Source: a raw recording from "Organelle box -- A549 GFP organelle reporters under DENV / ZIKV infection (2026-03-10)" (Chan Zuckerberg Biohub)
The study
Live human lung adenocarcinoma A549 cells, each well carrying one GFP-tagged organelle marker (NPM1, H2BC21, ACTB, SLC3A2 or G3BP1), were imaged in 3D every 6 h on a spinning-disk confocal, in two uninfected wells, a dengue-infected well and a Zika-infected well.

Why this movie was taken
It is one field of the Zika-infected well D5, from a collection that follows organelle reporters during infection; other fields of this marker cover Zika, dengue (C5) and uninfected wells (A5, B5). Left panel: GFP-tagged G3BP1, a marker for stress granules, as the archive's maximum projection, which may not span the full cell depth. Right panel: label-free phase of the same field, one plane. Scale 0.353 µm per pixel. There are only 4 frames, at 0, 6, 12 and 18 h after the first; filming began a few hours after virus was added, dose not given. No channel reports which cells are infected. Fluorescence is shown with gamma 0.7 and fixed contrast, and the brightest parts can saturate. Bleaching, drift and focus are uncorrected. Cells can move, divide or detach unseen between frames.

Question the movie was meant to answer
In a Zika-exposed well, do the distribution and brightness of G3BP1-GFP and the appearance of the cells change over 18 h or stay the same, and in which cells?

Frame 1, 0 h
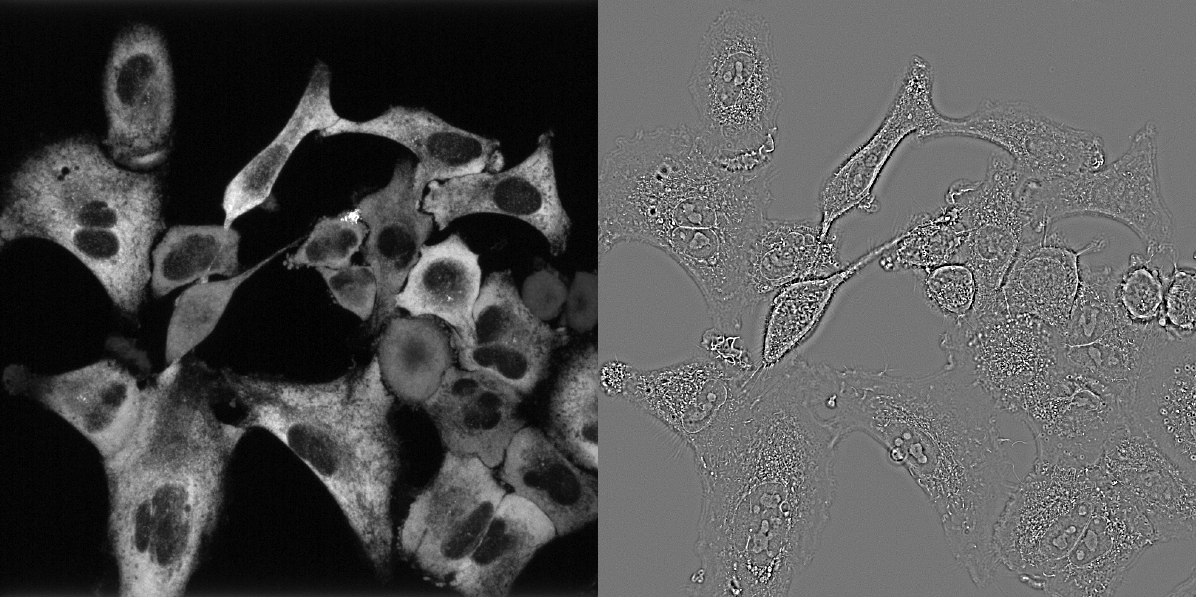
G3BP1 is a cytoplasmic RNA-binding protein that normally circulates as a soluble pool. When stress stalls translation initiation, for example after the kinase PKR senses viral double-stranded RNA and eIF2α is phosphorylated, mRNAs released from ribosomes bind G3BP1 and condense with it into stress granules. Zika replicates its RNA on remodelled ER membranes; in other work it often restrains granule assembly and uses G3BP1 to support replication. The movie therefore tests whether G3BP1 condenses, stays dispersed or changes in abundance as the cells live or die.

At this point most cells look unstressed by this measure: G3BP1 fills the cytoplasm almost evenly and is largely kept out of the nuclei. The spread A549 cells keep broad lamellae and clear nucleoli in phase, and several seem to hold two nuclei, which is not by itself a sign of infection. Reporter level differs between neighbours, probably from uneven expression and cell thickness. A few cells carry small foci, and one small cell has a very bright cluster at its ragged edge, which could be aggregate or debris as easily as stress granules. Two rounded, dim cells at the field's margin may be dividing, loosely attached or dying. None can be called infected.

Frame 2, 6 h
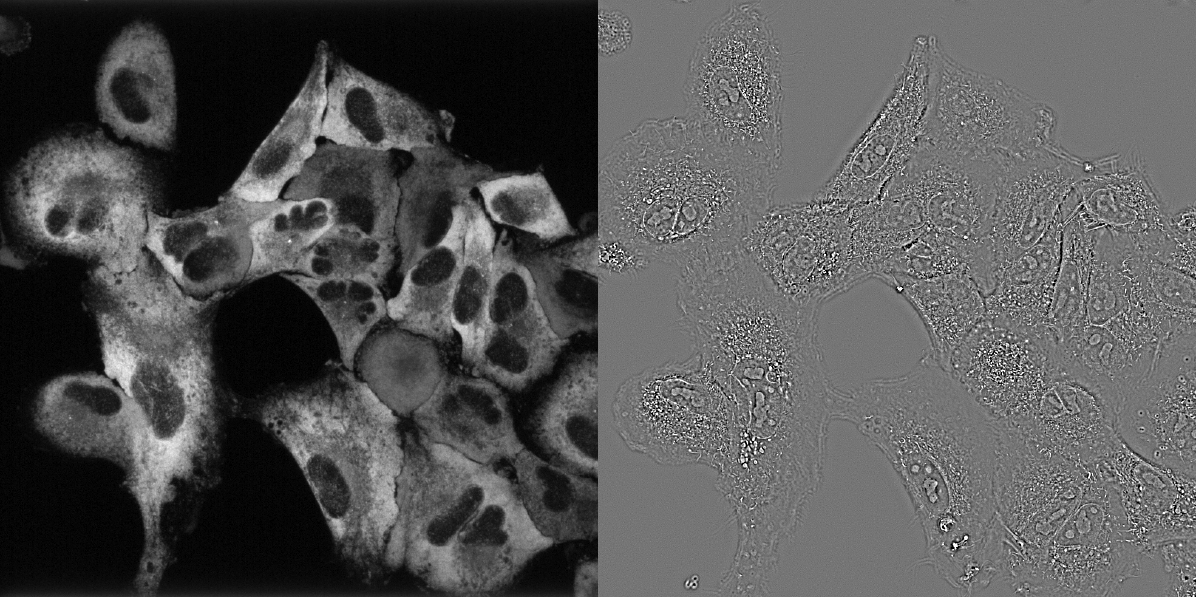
The cells remain spread and motile and show no visible stress-granule response: G3BP1 is still mostly dispersed through the cytoplasm, with only a few tiny foci, no more than at 0 h. The bright cluster on the small cell's edge is no longer visible, so it gives no evidence of a growing stress response. Cells have moved and spread into a more continuous sheet around a remaining gap. The two rounded cells at the margin no longer stand out as rounded, which weakens death as their explanation, though they cannot be traced. One thick, domed cell beside the gap still carries G3BP1 with almost no nuclear shadow, as at 0 h.

Nuclear shape is now easier to read. Three neighbouring cells beside the gap exclude G3BP1 from strongly lobed or multiple nuclei, in two of them arranged around a central patch of cytoplasm. Zika does build replication compartments beside the nucleus (PMC10754076), but lobed nuclei were already present elsewhere in this field at 0 h, and uninfected cells of this reporter line form the same rosettes around central cytoplasm. The shape is therefore probably a trait of the line, perhaps from faulty division, and does not point to infection. Small round voids in one large cell's cytoplasm are probably vacuoles or lipid droplets.

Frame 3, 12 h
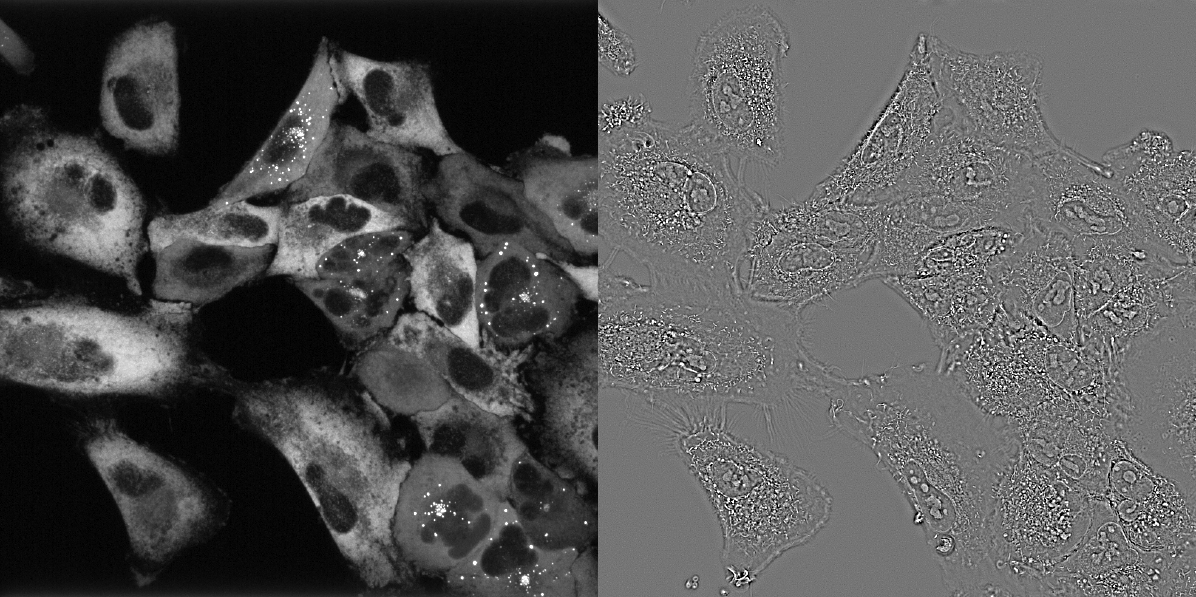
Between 6 and 12 h a subset of cells switched on what looks like a stress-granule response. In about eight cells, G3BP1 has condensed into many bright cytoplasmic foci roughly a micrometre across: the elongated cell at the sheet's upper edge, two adjoining cells beside the gap, a binucleate cell and another deeper in the sheet, and a group of three on its far side. In the elongated cell, almost smooth at 6 h, diffuse G3BP1 falls to roughly half its earlier brightness as foci appear, which fits recruitment from the soluble pool, though thinning or reduced synthesis could add to it.

Direct neighbours stay smooth, so the trigger acts cell by cell rather than across the well. Viral double-stranded RNA is the likely trigger. In other A549 work, Zika raises eIF2α phosphorylation through PKR only after 12 h (PMC10653888), and about a tenth of infected cells held stress granules at 24 h (PMC10830107). Double-stranded RNA in A549 can instead activate RNase L, giving small, round G3BP1 bodies that are not stress granules (PMC7008361), and this movie cannot separate the two. Most foci-bearing cells have lobed or paired nuclei, including two of the three lobed cells seen at 6 h, but the elongated cell's nucleus is oval and the third lobed cell is still smooth, so shape is no reliable guide. Foci-bearing cells remain attached; smooth cells near the gap have moved apart, one trailing retraction fibres.

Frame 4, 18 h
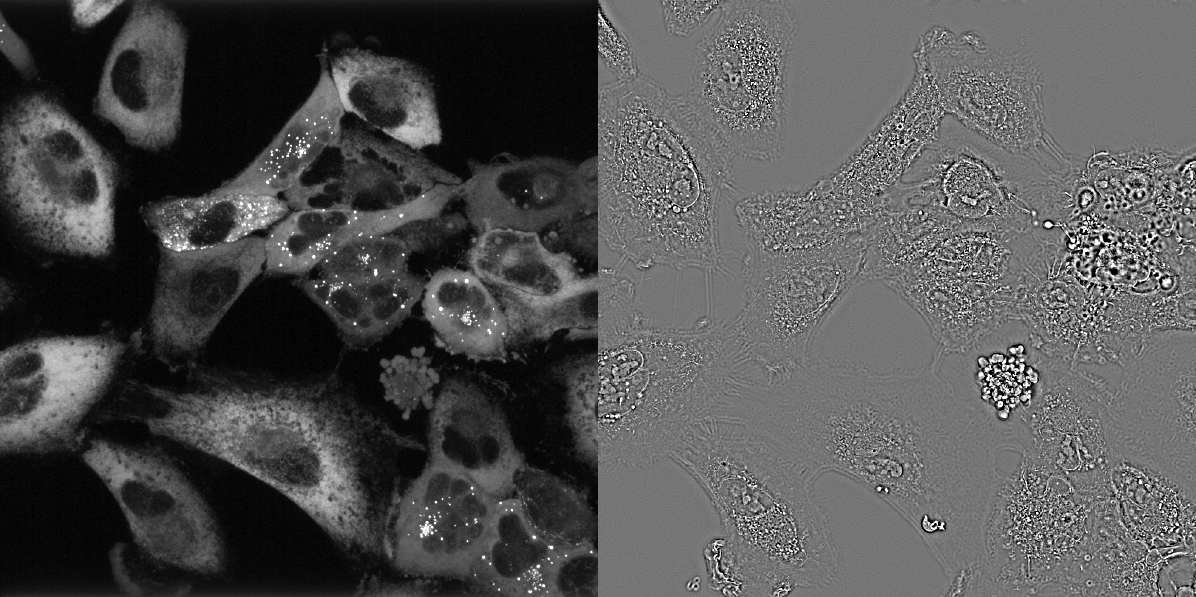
The G3BP1 condensation has lasted in most responding cells and recruited more. It persists in the elongated cell, the adjoining pair beside the gap and two of the far group, although 6 h sampling cannot exclude foci dissolving and reforming. The third, dim cell of the far group has lost its larger foci and keeps only fine puncta along one border, so the response may reverse or the cell may be failing. Two neighbours that were bright and nearly smooth at 12 h have converted. One carries dense fine foci in still-bright cytoplasm, probably recent assembly; the other, the last of the three lobed cells beside the gap, has fewer, larger foci in dimmer cytoplasm, consistent with drawing down its soluble pool. This stagger fits infections reaching a double-stranded-RNA threshold at different times. The large cells across the gap and the dim cell touching a converted one keep G3BP1 dispersed.

Damage has also appeared. Where the domed, smooth cell sat beside a spread neighbour, a grape-like cluster of blebs now holds dim G3BP1 with only tiny puncta, probably an apoptotic cell; if so, abundant foci need not precede death. Deeper in the sheet, where foci-bearing cells lay at 12 h, phase shows a coarsely vacuolated mass and beads of cell debris. A dim neighbour has drawn in its body and shows large patches without G3BP1 that look flat in phase, more like thinned or torn lamella than vacuoles. Zika causes massive vacuolation in other cells (PMC7508361), but here infection is not shown.

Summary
G3BP1 moves between a soluble cytoplasmic pool and RNA-protein condensates, which form when stress stalls translation initiation. At 0 h and 6 h nearly all cells kept it dispersed, with only small, sparse foci. By 12 h about eight cells had condensed G3BP1 into many bright foci, possibly stress granules, while direct neighbours stayed smooth. At 18 h foci persisted in most of these cells that can be followed, had faded in one, and had appeared in at least two more. One cell had broken into a blebbed cluster, probably by apoptosis, and a region deeper in the sheet was coarsely vacuolated. This staggered, cell-by-cell onset fits viral double-stranded RNA acting at different times. It could act through PKR, which drives Zika's late eIF2α phosphorylation in A549 (PMC10653888), or through RNase L, whose small G3BP1 bodies in A549 are not stress granules (PMC7008361). Neither virus, PKR, eIF2α nor RNase L was imaged.

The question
Largely answered for distribution. G3BP1 condensed in a subset of cells between 6 and 12 h, and in more by 18 h: the elongated upper cell, cells beside the gap, cells deeper in the sheet and a far group. Bright foci rose from about 20 in the field at 0 and 6 h to about 140 and 180 at 12 and 18 h. Another Zika field and a dengue field rose similarly, while three fields from both uninfected wells stayed at their starting level, so the change goes with virus exposure. The large cells across the gap kept G3BP1 dispersed. Mean cell brightness fell about a fifth, but uninfected fields also dimmed by about a tenth, so a loss of total G3BP1 is not established. Cell appearance changed mainly at 18 h, with blebbing and vacuolation. Lobed nuclei also occur in uninfected cells and do not mark infection. Which cells are infected stays unknown, and each condition is one or two wells.

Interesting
1. Foci differ between cells: one 18 h cell has dense fine foci in bright cytoplasm, others have fewer, larger foci in dim cytoplasm. This could reflect maturation by fusion, or a mix of stress granules and RNase L bodies. Moderate confidence in the difference, low in the cause. Minute-scale imaging, PKR and RNase L knockouts, and cycloheximide, which should dissolve canonical granules, would test it.

2. In the far group, a cell with lobed nuclei gathers foci in the cytoplasm its nuclei surround at 12 and 18 h. Uninfected cells have the same nuclear rosettes, often with one small G3BP1 dot in that central space, so foci may collect at a normal centre such as the microtubule-organising centre, rather than at viral membranes. The arrangement is clear, its cause uncertain. Staining for double-stranded RNA, NS3, pericentrin and G3BP1, plus nocodazole, would separate these.

3. Damage and foci do not coincide consistently: the blebbed cell lies where smooth cells sat, yet the vacuolated region lies where foci-bearing cells had been. Condensation might delay death, or the two may be independent. Low confidence, because identities are uncertain. Frequent tracking with caspase and viral reporters, with and without G3BP1/2, would test it.

